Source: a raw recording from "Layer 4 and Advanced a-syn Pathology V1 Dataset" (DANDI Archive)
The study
Alpha-synuclein preformed fibrils, which seed Lewy-like aggregates, were injected into mouse primary visual cortex (V1). Neuronal calcium was then imaged in vivo, in layer 4 at 3-6 months after injection and, in a different mouse line, at a later stage of pathology.

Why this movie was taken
It is one of many recordings collected to follow V1 activity; it was not chosen for what it shows and may be uneventful. Live Scnn1a-Cre:GCaMP8s mouse 1001, 3 months after injection; the file does not say whether it received fibrils or was a control. The run is labelled DG, read as drifting gratings; stimulus times are not stored. Two-photon GCaMP8s, mainly in layer 4 excitatory neurons, brightens when they fire; it does not label aggregates. Left: fluorescence, fixed contrast. Right: dF/F in the same field, against each pixel's 30th percentile in this clip, black 0% to white +73%; speckle is noise, embossed edges are motion. Recorded at 10 Hz; four raw frames averaged per movie frame (0.4 s), blurring brief events; 150 frames, 0-59.6 s, an excerpt of a longer run. Rigidly aligned, smoothed, no bleaching correction. Scale and depth not recorded; orientation may be rotated or mirrored.

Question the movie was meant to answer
Which labelled neurons change in fluorescence during the visual-stimulation run, when, and how are these changes distributed in the field?

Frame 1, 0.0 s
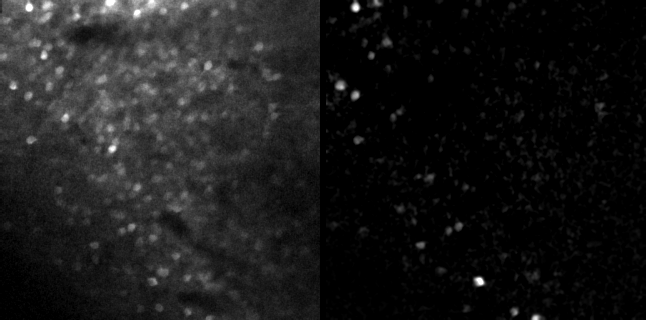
The tissue is primary visual cortex in a live mouse, where the labelled cells are mainly layer 4 excitatory neurons. These neurons receive visual input from the thalamus and pass it to other cortical layers. In mouse V1, many fire preferentially to particular grating orientations or directions, so a drifting grating should recruit a subset rather than the whole population. Firing opens voltage-gated calcium channels, and GCaMP8s brightens as it binds the calcium that enters. The run asks which neurons respond and how reliably; in the wider study, whether alpha-synuclein seeding alters this. This animal's treatment is unknown, and aggregates are not labelled.

Many round somata are packed between dark, elongated gaps that are probably blood vessels or their shadows. Activity is already sparse and scattered: a minority of somata stand above their own baselines, most strongly one beside the lower vessels, with a few others near the field edges, including an adjacent pair. Most neurons are near baseline. Resting brightness is a poor guide to firing, since the bright soma in the mid-field shows almost no dF/F; it may simply hold more indicator. Whether the active cells are answering a grating or firing spontaneously cannot be told from one frame without stimulus times.

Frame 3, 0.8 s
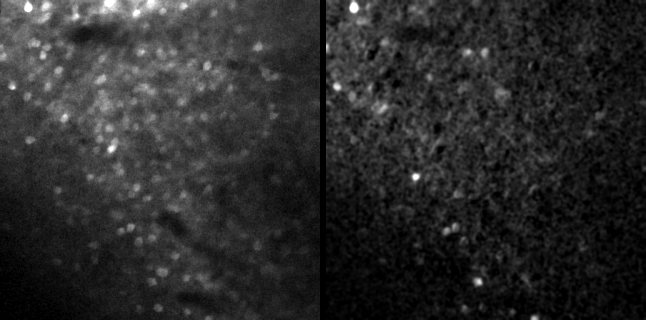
Different neurons are now active, while some of the earlier ones wind down. One soma in the left-middle field, near baseline at first, rises by 0.4 s and is among the strongest by 0.8 s, as expected if a burst of spikes loads it with calcium. Two neighbours below the upper vessel become visible only at 0.8 s. Meanwhile the soma beside the lower vessels dims but stays elevated, and one of the two cells near the left edge fades more than its partner, so these neurons are not changing in step.

A weaker rise also spreads between the somata, first on the left at 0.4 s and then across most of the field. This could be shared activity in the neuropil, the mesh of dendrites and axons, perhaps evoked by a grating or a change in arousal. However, the tissue shifts sideways at 0.8 s, and a small accompanying focus change could cause part of this rise and some of the newly bright cells.

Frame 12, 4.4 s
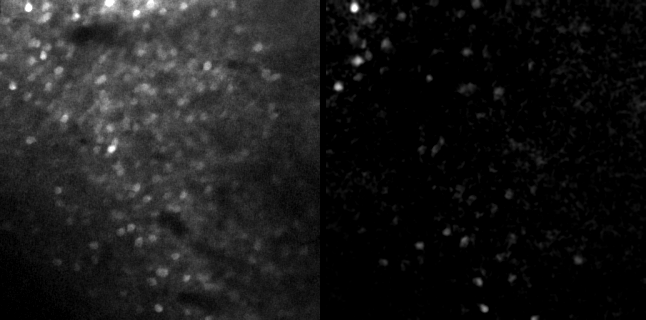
Activity passes between partly overlapping groups of neurons rather than rising across the whole population. The left-middle soma fades by 1.6 s and is near baseline by 2.0 s, as expected when firing stops and calcium is cleared. A loose row of neurons beside the mid-field vessel rises meanwhile, strongest at 2.0-2.8 s, then weakens by 3.2-3.6 s, although one stays bright to 3.6 s. The soma beside the lower vessels, dim at 1.6-2.4 s, brightens again at 3.2 s with several lower neighbours, and cells in the upper-left field follow. Two somata near the upper-left edges stay elevated throughout.

Successive gratings or phases of one drifting grating could recruit such sets, as could spontaneous firing; without stimulus times these cannot be separated.

The background between cells drops almost everywhere, by about 13%, between 4.0 and 4.4 s. So abrupt a fall may reflect a brightness change, but its uniformity does not exclude neuropil, whose activity in mouse V1 layer 2/3 is coherent over at least 200 micrometres (PMC5519560). The earlier diffuse rise therefore stays ambiguous.

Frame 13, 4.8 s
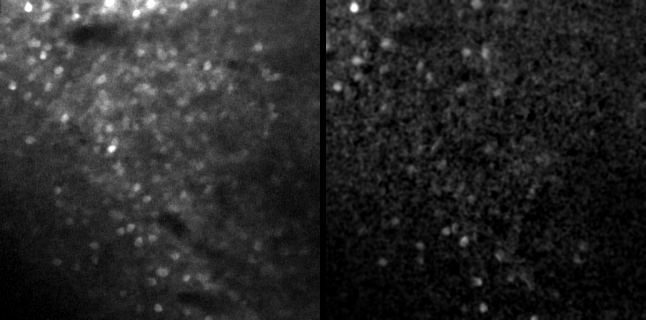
Only a few neurons change, and in both directions, while most of the active group carries over. One soma in the upper-middle field goes from barely visible to about as bright as its active neighbour, and a small soma appears beside one already active below the upper vessel. These are the best candidates for new firing, because they gain more than the tissue around them. Two somata near the left edge stay elevated but dim, and a cell at the middle right of the upper field also weakens, probably as calcium clears after firing slows. Lower neurons near the vessels mostly remain active.

The background between cells rises again almost everywhere, undoing much of the drop at 4.4 s. Such a quick, field-wide reversal fits a brief brightness fluctuation, though shared neuropil activity remains possible. The upper vessel cannot decide between them: its blurred fluorescence rises almost as much as that of the tissue around it, and it looks darker mainly because the dF/F view damps dim areas. Faint new spots elsewhere are therefore not reliable responses.

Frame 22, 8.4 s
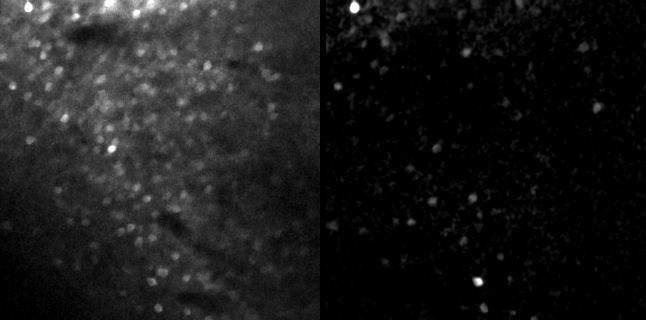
Activity moves on to another sparse set of neurons, each on its own time course. By 5.6 s a soma just above the mid-field vessel fires strongly, stays bright at 6.0 s, then fades to a weak signal by 7.2 s, as expected when spiking slows and calcium is cleared. In the upper-middle pair, the already active cell brightens to a peak near 5.6 s, while its newly visible neighbour peaks at 5.2 s, falls to about half by 6.0 s and lingers weakly to 7.6 s. Its rise at 4.8 s was therefore modest but real. Later, by 7.2 s, a lower-left soma and one near the right edge switch on. A soma near the lower vessel, active at 4.8 s but near baseline at 5.6-6.4 s, rises again and is strongest at 7.6-8.0 s.

Such handover could reflect changing gratings or spontaneous firing. The background falls across most of the field between 8.0 and 8.4 s, so the simultaneous dimming of many somata may be partly focus or brightness change; the lower soma stays bright despite it.

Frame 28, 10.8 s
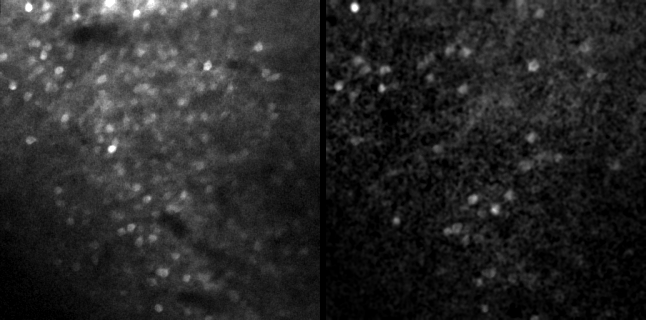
Activity shifts from the lower soma to neurons around the mid-field vessel, then into the upper field. The lower soma stays bright at 8.8 s and fades sharply by 9.2 s, a decay expected as spiking slows and calcium is cleared. It remains weakly raised, by about 20-30%, to 10.8 s, so occasional spikes may continue. At 9.2 s two neurons just above the mid-field vessel join a weakly active neighbour, and this trio stays elevated to 10.8 s, which suggests continued or repeated firing. A close pair in the upper-left field also rises at 9.2 s and persists, while two other upper neurons peak at 9.2-9.6 s and then weaken.

One upper-right soma instead climbs steadily from 9.6 to 10.8 s, probably as successive spikes add calcium; its rim outshines its centre, as expected if the nucleus excludes the indicator.

By 10.8 s the background rises most in the upper middle-right field. This regional pattern fits local neuropil activity better than the earlier field-wide flickers did, but uneven focus change remains possible.

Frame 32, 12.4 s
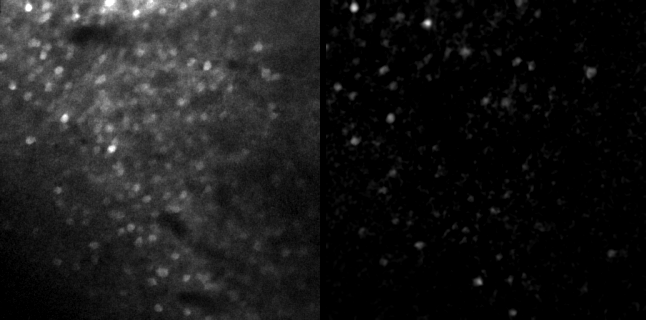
Activity leaves the mid-field vessel and passes to neurons on the left and at the bottom of the field, again cell by cell. The trio above the vessel weakens at 11.2 s and is near baseline by 11.6 s, and the upper-right soma that had been climbing also declines, as expected once firing slows and calcium is cleared. The lower soma that was bright at 8.8 s and had lingered weakly fires again, its signal roughly doubling by 11.2 s, probably with a second burst of spikes, while a left-edge neuron and a lower-left one build up to 11.6 s. A left-middle soma follows, distinct by 12.0 s.

The background falls first on the right, then below, and almost everywhere by 12.4 s, so simultaneous dimming may not all be calcium clearance. An upper-left soma and another at the upper right brighten despite this fall, making them the most convincing new responses. Inactive somata keep their contrast as the background shifts from region to region, which a uniform light change or a large focus shift would not explain. My neuropil reading at 10.8 s therefore stands as the likelier one, though unproven.

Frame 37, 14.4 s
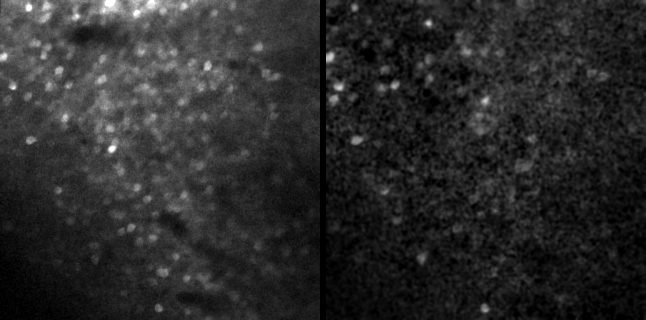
Activity gathers in a cluster of neurons in the upper-left field and around one upper-middle soma, while most of the previous set switches off. The left-middle soma is nearly gone by 13.2 s, and the neuron near the lower vessels fades by 13.6 s, as calcium is cleared after firing. The upper-right neuron peaks briefly at 12.8 s and then weakens. A soma near the left edge builds to 13.6 s and stays elevated. Its neighbours nearer the upper-left edge join at 13.6-14.0 s and persist to 14.4 s, which suggests continued firing.

The upper-middle soma brightens from 13.2 s and holds, with a softer patch just below it. That patch survives the background dip at 14.0 s, so it is probably local activity, perhaps from dendrites or slightly out-of-focus cells. The broader rise at 13.6 s, and again at 14.4 s, resembles the earlier field-wide flickers and does not establish a population response.

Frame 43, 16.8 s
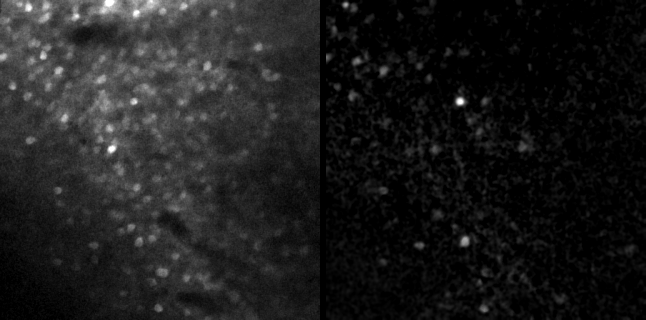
The upper-left group hands over to a few separately timed neurons, one of which fires very strongly. This soma, just left of the upper-middle one active earlier, rises weakly at 15.2-15.6 s, jumps by 16.0 s and stays bright to 16.8 s, probably because repeated spikes keep loading it with calcium. It was inconspicuous in fluorescence beforehand and stands out even as the background falls, so a focus or brightness change alone is unlikely. The neuron immediately above it rises only briefly, and the older upper-middle neuron fades, so even close neighbours follow different inputs or thresholds.

Lower down, one soma peaks at 15.6 s and is faint by 16.8 s, as expected from a burst followed by calcium clearance. Another, beside the mid-field vessel, builds from 16.0 to 16.8 s.

The left-edge neuron holds until 15.2 s and then drops. Because the background falls first on the right and then almost everywhere, widespread dimming cannot be read as coordinated silencing.

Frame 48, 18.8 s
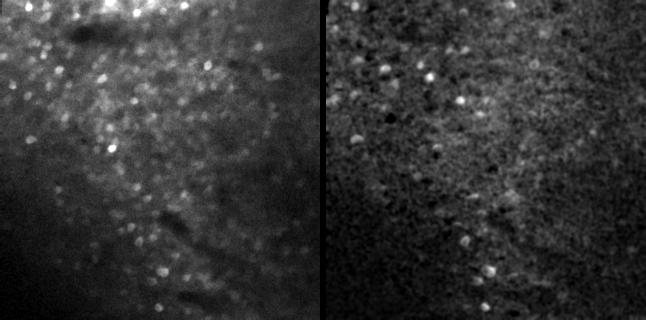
The very active upper-middle neuron gradually winds down while a separate pair above and to its left takes over. Its signal declines from 17.6 to 18.4 s, as expected if spiking slows and calcium is cleared. In the pair, the lower soma builds from 17.6 s and its neighbour becomes distinct by 18.4 s, probably as repeated spikes add calcium. An upper-right neuron emerges by 18.0 s and peaks at 18.4 s, its rim brighter than its centre. It then weakens although the tissue around it brightens, so its brief response is probably real. The soma beside the mid-field vessel fades by 18.4 s, and one nearer the lower vessels is strongest at 18.8 s.

One left-middle soma instead turns darker than its brightening surroundings at 18.4-18.8 s. It may have paused its usual firing, or slipped slightly out of focus.

The background surges at 18.8 s, mostly through the middle and right. Neuropil activity or arousal could contribute, but faint horizontal streaks suggest movement, so cells that brighten only then, including the upper-middle neuron's rebound, are uncertain.

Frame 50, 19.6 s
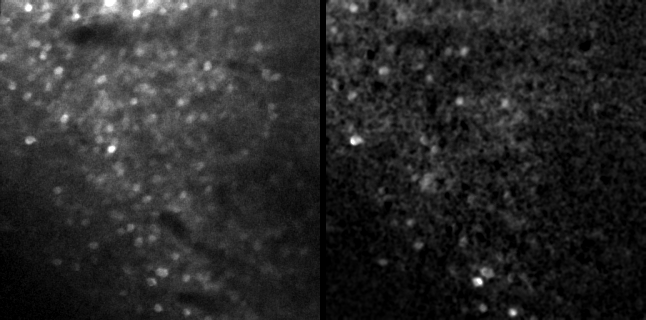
Firing passes between close neighbours beside the lower vessels. The soma that was strongest at 18.8 s dims, while the one at its lower-left side, weak until then, jumps by 19.2 s and stays bright. A second soma near the bottom edge appears at 19.2 s and strengthens by 19.6 s, and a left-edge neuron also builds. All three gain while the background falls across most of the field, so they are convincing calcium rises, probably from bursts of spikes. A soma to the right of the upper-middle neuron becomes distinct only at 19.6 s.

The upper-left pair fades sharply, as expected if spiking stops and calcium is cleared. The upper-middle neuron remains bright at 19.2 s despite the background drop and then dims, so I was too cautious about its rebound: renewed firing is likely. The dark left-middle soma recovers by 19.2 s and rises to about 15% above its baseline by 19.6 s. Its dimming had begun by 18.0 s, before the probable movement, so a lull in firing followed by a little renewed spiking fits better than a focus slip alone.

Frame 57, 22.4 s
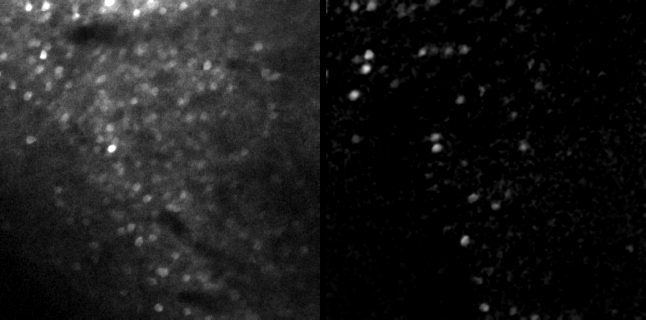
Activity passes from the lower neurons through the mid-field to the upper left. The left-edge neuron fades by 20.4 s and the strong lower one by 21.6 s, as calcium clears. A soma just above the mid-field vessel jumps at 20.0 s, stays bright to 20.8 s and then winds down, while one below it holds to 22.4 s. The upper-middle neuron peaks around 20.8 s, probably with another burst.

An upper-left soma that was darker than its surroundings until 20.8 s then brightens clearly by 22.4 s, beside a neighbour already bright at 21.6 s. It had probably been unusually quiet, below a baseline raised by frequent firing. Another soma lower in that group joins by 22.0 s.

The brightest resting soma in the mid-field, which had risen modestly at 9.2-10.8 and 17.2-18.8 s, now gives its clearest signal, about 45% at 22.0 s, with the cell above it active from 20.4 s. Sideways smearing at 22.0 s suggests movement, but both stay distinct as the background collapses, so indicator-rich cells are not necessarily silent. That collapse need not mean silenced somata; a brightness change or a falling shared neuropil signal could produce it.

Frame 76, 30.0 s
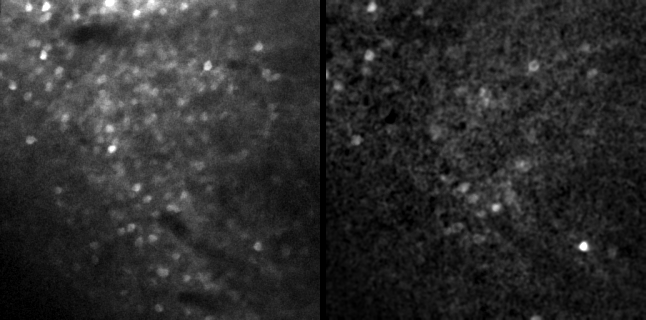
Firing passes from the lower field to neighbouring upper-right neurons, then to an isolated lower-right cell. Several somata at and just above the bottom edge flare at 23.6 s and are faint by 24.8 s, as expected after short bursts. The mid-field and upper-left groups also wind down. By 24.8 s one upper-right soma fires very strongly while a neighbour two to three cell diameters away is weaker; it fades by 27.2 s, as that neighbour rises to its own peak at 28.8 s. Their main peaks are therefore about 4 s apart, perhaps because they prefer different stimuli, though spontaneous firing would look similar. A left-edge soma instead rises repeatedly, with peaks near 25.2, 27.6 and 28.8 s and lulls at 24.4 and 28.4 s, probably from separate bursts.

At 30.0 s the lower-right soma, inconspicuous at 28.8 s, far exceeds its surroundings, so this is a real calcium rise. A ring-like upper-right soma and a cluster above the mid-field vessel also stand out, but the whole background has risen, so the cluster's diffuse part could be neuropil activity, focus or brightness.

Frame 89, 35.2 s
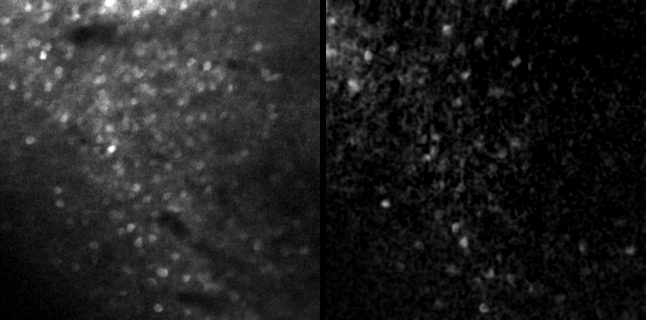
Firing moves from the lower-right and upper-right neurons to separate cells on the left and beside the mid-field vessel. The isolated lower-right soma declines from 30.0 s but stays visible to 34.4 s, long enough to suggest that slower spiking continues alongside calcium clearance. The ring-like upper-right neuron is gone by 32.8 s. A soma just below the mid-field vessel switches on by 32.8 s, peaks around 33.6 s and weakens by 35.2 s, while its neighbour joins later. A lone lower-left soma rises at 33.6 s and is strongest at 34.4-34.8 s although the background is falling, so it is a convincing response.

The brightest resting mid-field soma rises again at 32.8-33.6 s, confirming that it is not silent.

The upper-left tissue also glows at 32.8-33.6 s around an active pair, rising about 20%. The nearby vessel rises almost as much, about 15%, because blurred light from neighbouring tissue fills it; it therefore does not separate neuropil activity from a light-level or focus change. The glow's confinement to the upper part of the field still makes local neuropil activity plausible.

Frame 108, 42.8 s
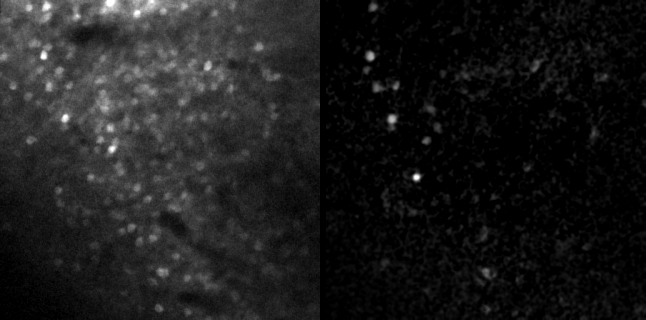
After a lull, firing concentrates in a few left and upper-left neurons, in staggered order. Few cells stand out at 36.4-37.6 s, and the lone lower-left soma is gone, as expected once spiking stops and calcium clears, although the field-wide background drop exaggerates the quiet. At 38.0-38.8 s the soma almost touching it fires strongly, about 4 s after its neighbour's peak, together with one upper-left soma and another at the upper-left corner. A left-middle soma then fires strongly by 39.2 s and a neuron next to the brightest resting soma joins. Both stay bright at 40.4 s after the background has collapsed, so these are convincing calcium rises, probably from repeated spikes. A smaller soma below them is weak until 40.4 s but strong by 40.8 s and again at 42.4-42.8 s, as the earlier two wind down. Upper-left neurons build up by 41.6 s and largely persist.

At 38.4-39.2 s the background surges while several somata turn darker than their surroundings. That opposition suggests a focus shift, perhaps with neuropil activity, rather than paused firing; one such dark upper-left cell is active by 41.6 s. The brightest resting soma, however, stays relatively dim until about 41.6 s, after the surge has gone, so it may also be firing less.

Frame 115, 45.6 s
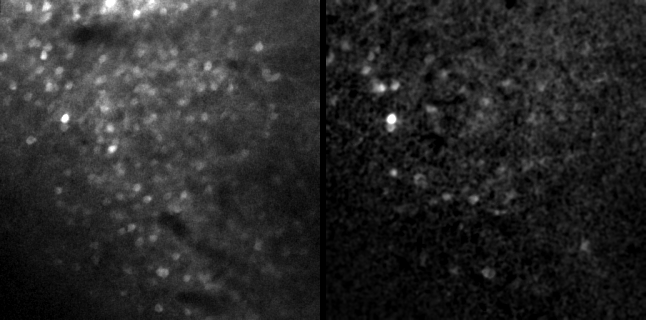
One left-side neuron dominates, firing hard while most other active cells wind down. It is the same left-middle soma that fired at 39.2 s: it had only partly decayed by 42.4 s, jumps again by 43.2 s and stays intense to 45.6 s, even when the background nearly vanishes at 44.0 s. Fluorescence rises too, so this is a real calcium rise, probably sustained by repeated bursts. The dF/F display saturates, so a steady appearance could hide individual bursts.

The smaller soma below it holds until 43.6 s, weakens at 44.0 s and is only faint by 45.2 s, as expected when spiking stops and calcium is cleared. A cell to its left appears by 44.8 s and persists weakly. The uppermost strong soma on the left also fades, while a pair between it and the dominant neuron rises at 45.2-45.6 s; one of the pair had dropped to near baseline at 44.0 s, which suggests renewed firing.

The background recovers broadly by 45.6 s, mainly in the upper and right field. Neuropil activity and brightness change both remain possible; inactive somata keep their contrast here, so a large focus shift is unlikely.

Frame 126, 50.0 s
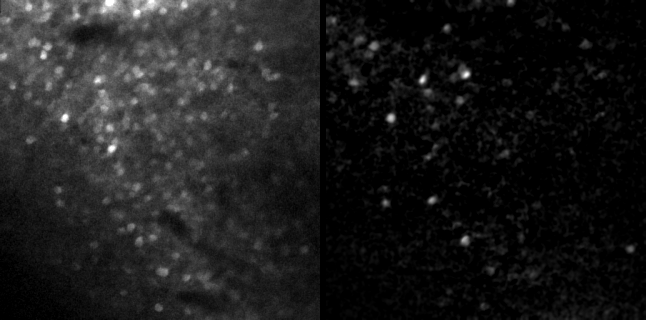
The dominant left neuron finally winds down as two upper-middle neurons take over. It stays intense to 48.4 s, then is clearly weaker at 49.2-50.0 s, as expected if spiking slows and calcium is cleared. The pair above it drops out by 47.2 s although the background is rising, so that decline is real. Two lower neurons flare at 47.2 s; the one near the bottom edge fades sooner, probably after a shorter burst.

One upper-middle soma is strong by 48.0 s and a second, to its right, by 48.4 s. Both persist to 50.0 s as the background collapses, which suggests repeated firing, whereas a cell touching the second is distinct only briefly. A soma just below the mid-field vessel also builds to 49.2 s and holds, and one to the vessel's left is distinct by 50.0 s.

At 48.0 s the background surges while many somata, including the brightest resting one, turn darker than their surroundings. This repeats the 39.2 s pattern and strengthens the focus-shift reading over paused firing.

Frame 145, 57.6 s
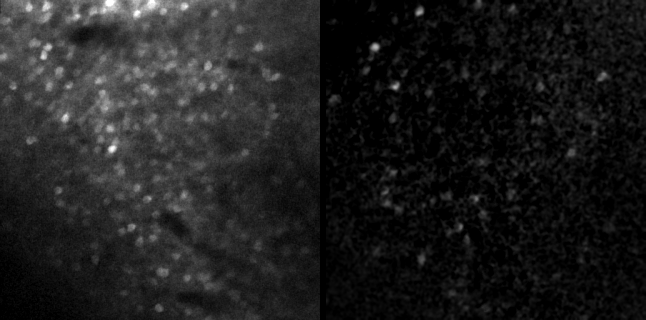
Firing moves to the upper-left field, where one neuron becomes the strongest cell as the upper-middle pair winds down. This soma is weakly raised at 50.0 s and near baseline at 51.2 s. It is bright by 52.4 s and intense from 53.2 to 56.0 s, with raw fluorescence rising too. It outlasts the background collapse at 56.4 s and is clearly weaker by 57.6 s, probably a few seconds of repeated spiking followed by calcium clearance. A second upper-left soma joins more briefly, strongest at 53.2-53.6 s.

The left member of the upper-middle pair fades by 53.6 s. The right one fades by 52.8 s, rises again to a peak at 54.4 s and is weak by 56.4 s, which suggests another burst. The earlier dominant left neuron nearly reaches baseline by 53.6-54.0 s, then recovers modestly at 55.2-56.4 s, suggesting some renewed firing. A bottom-edge soma is active at 51.2-52.8 s, fading by 53.6 s; an upper-left corner cell holds to 55.2 s.

Two other upper-left neurons emerge late, one near the top edge at 56.4 s and another by 57.6 s. The background instead brightens mainly on the right at 57.6 s, so it cannot explain these responses.

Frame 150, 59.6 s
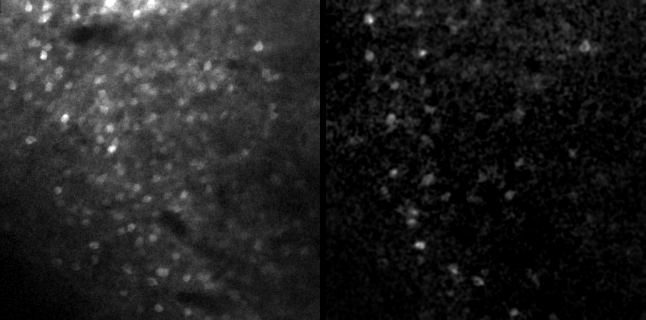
Activity passes from neurons around the mid-field vessel to separate cells on the left, at the bottom and in the upper field. Two somata just above that vessel strengthen from 58.0 s, together with a third farther right, and hold to 59.2 s. Another between them appears only at 58.8 s, its rim brighter than its centre. All four are weak by 59.6 s, probably as short bursts end and calcium clears, although the falling background exaggerates the fade. A lower-left soma instead builds from 59.2 s and is strongest at 59.6 s despite that fall, so it is a convincing response. An upper-left corner cell and an upper-right neuron also rise late, the latter visibly brighter in fluorescence too.

The excerpt therefore ends as it began, with a changing minority of neurons active, staggered even among neighbours. Such sparse turnover is compatible with selective grating responses, but stimulus times and repeats are needed to separate these from spontaneous firing.

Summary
In mouse V1, layer 4 excitatory neurons receive thalamic visual input. When they spike, calcium enters and GCaMP8s brightens, then dims as calcium is cleared. Throughout the minute, a small, changing minority of neurons was active. Lower and left-edge cells led at 0.0 s, and cells around the mid-field vessel were active at 10.8 s. Upper-middle, upper-left and lower neurons followed at 16.0-19.6 s, and nearby upper-right cells at 24.8-28.8 s. An isolated lower-right soma rose by 30.0 s. Some rises lasted under a second or two, whereas one left neuron stayed active from 39.2 to about 50 s, dipping only partly near 42.4 s, and an upper-left one was bright from about 52.4 to 56.8 s, probably through repeated spiking. At 59.6 s, separate left, bottom and upper cells were active. The tissue between somata also brightened and dimmed repeatedly. Focus shifts probably contribute at a few moments, chiefly 48.0-48.8 s. The rest mixes brightness change with shared neuropil activity in unknown proportion.

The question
The movie answers the question partly. It shows clearly that individual somata across the left, middle and lower field and the upper right change at different times, with few active cells at the far right. The strongest evidence comes from cells that rise or stay bright while the background falls: 16.0-16.8, 19.2-19.6, 34.4, 44.0, 56.4 and 59.6 s. Cells that changed together with the background, as at 4.4, 18.8 and 48.0 s, are less certain. A small part of the background follows a 4 s rhythm that falls at nearly the same run time in three other grating runs, two from other mice, but was not detected in one spontaneous run. It is therefore probably stimulus-locked, and neuropil is a good candidate, since it responds reliably and coherently to gratings in V1 layer 2/3 (PMC5519560). Onsets of the individual somata did not lock clearly to this rhythm. The spatial distribution also depends on uneven labelling and focus. Without stimulus times and repeats, no single cell's rise can be assigned to a grating, and with treatment unknown, nothing can be concluded about alpha-synuclein.

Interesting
1. Close neighbours often fire apart: an almost touching lower-left pair peaks about 4 s apart (34.8 and 38.8 s), two upper-right cells a few diameters apart do the same (24.8 and 28.8 s), and a lower pair hands over at 18.8-19.2 s. This could reflect the mixed, only weakly clustered tuning known in mouse V1 (PMC4974656). I am confident of the staggering, not its cause. Test: align repeated gratings to stimulus times and map each cell's tuning.

2. A few neurons stay active for about four seconds or more (39.2-50, 52.4-56.8 s). This could be sustained visual drive, a behavioural state or unusual excitability. The rises are real; repeated spiking is probable, since display saturation and averaging hide individual bursts. Test: faster imaging with targeted electrical recording, tracking running and pupil, then comparing fibril and control mice.

3. Some somata turn darker than brightening surroundings. At 48.0-48.8 s many do so as the tissue blurs, and at 39.2 s several do, so focus shift is most likely. The left-middle soma at 18.4-18.8 s had dimmed gradually beforehand, so a lull in its firing is more likely there. Test: a calcium-insensitive second fluorophore and volumetric imaging.

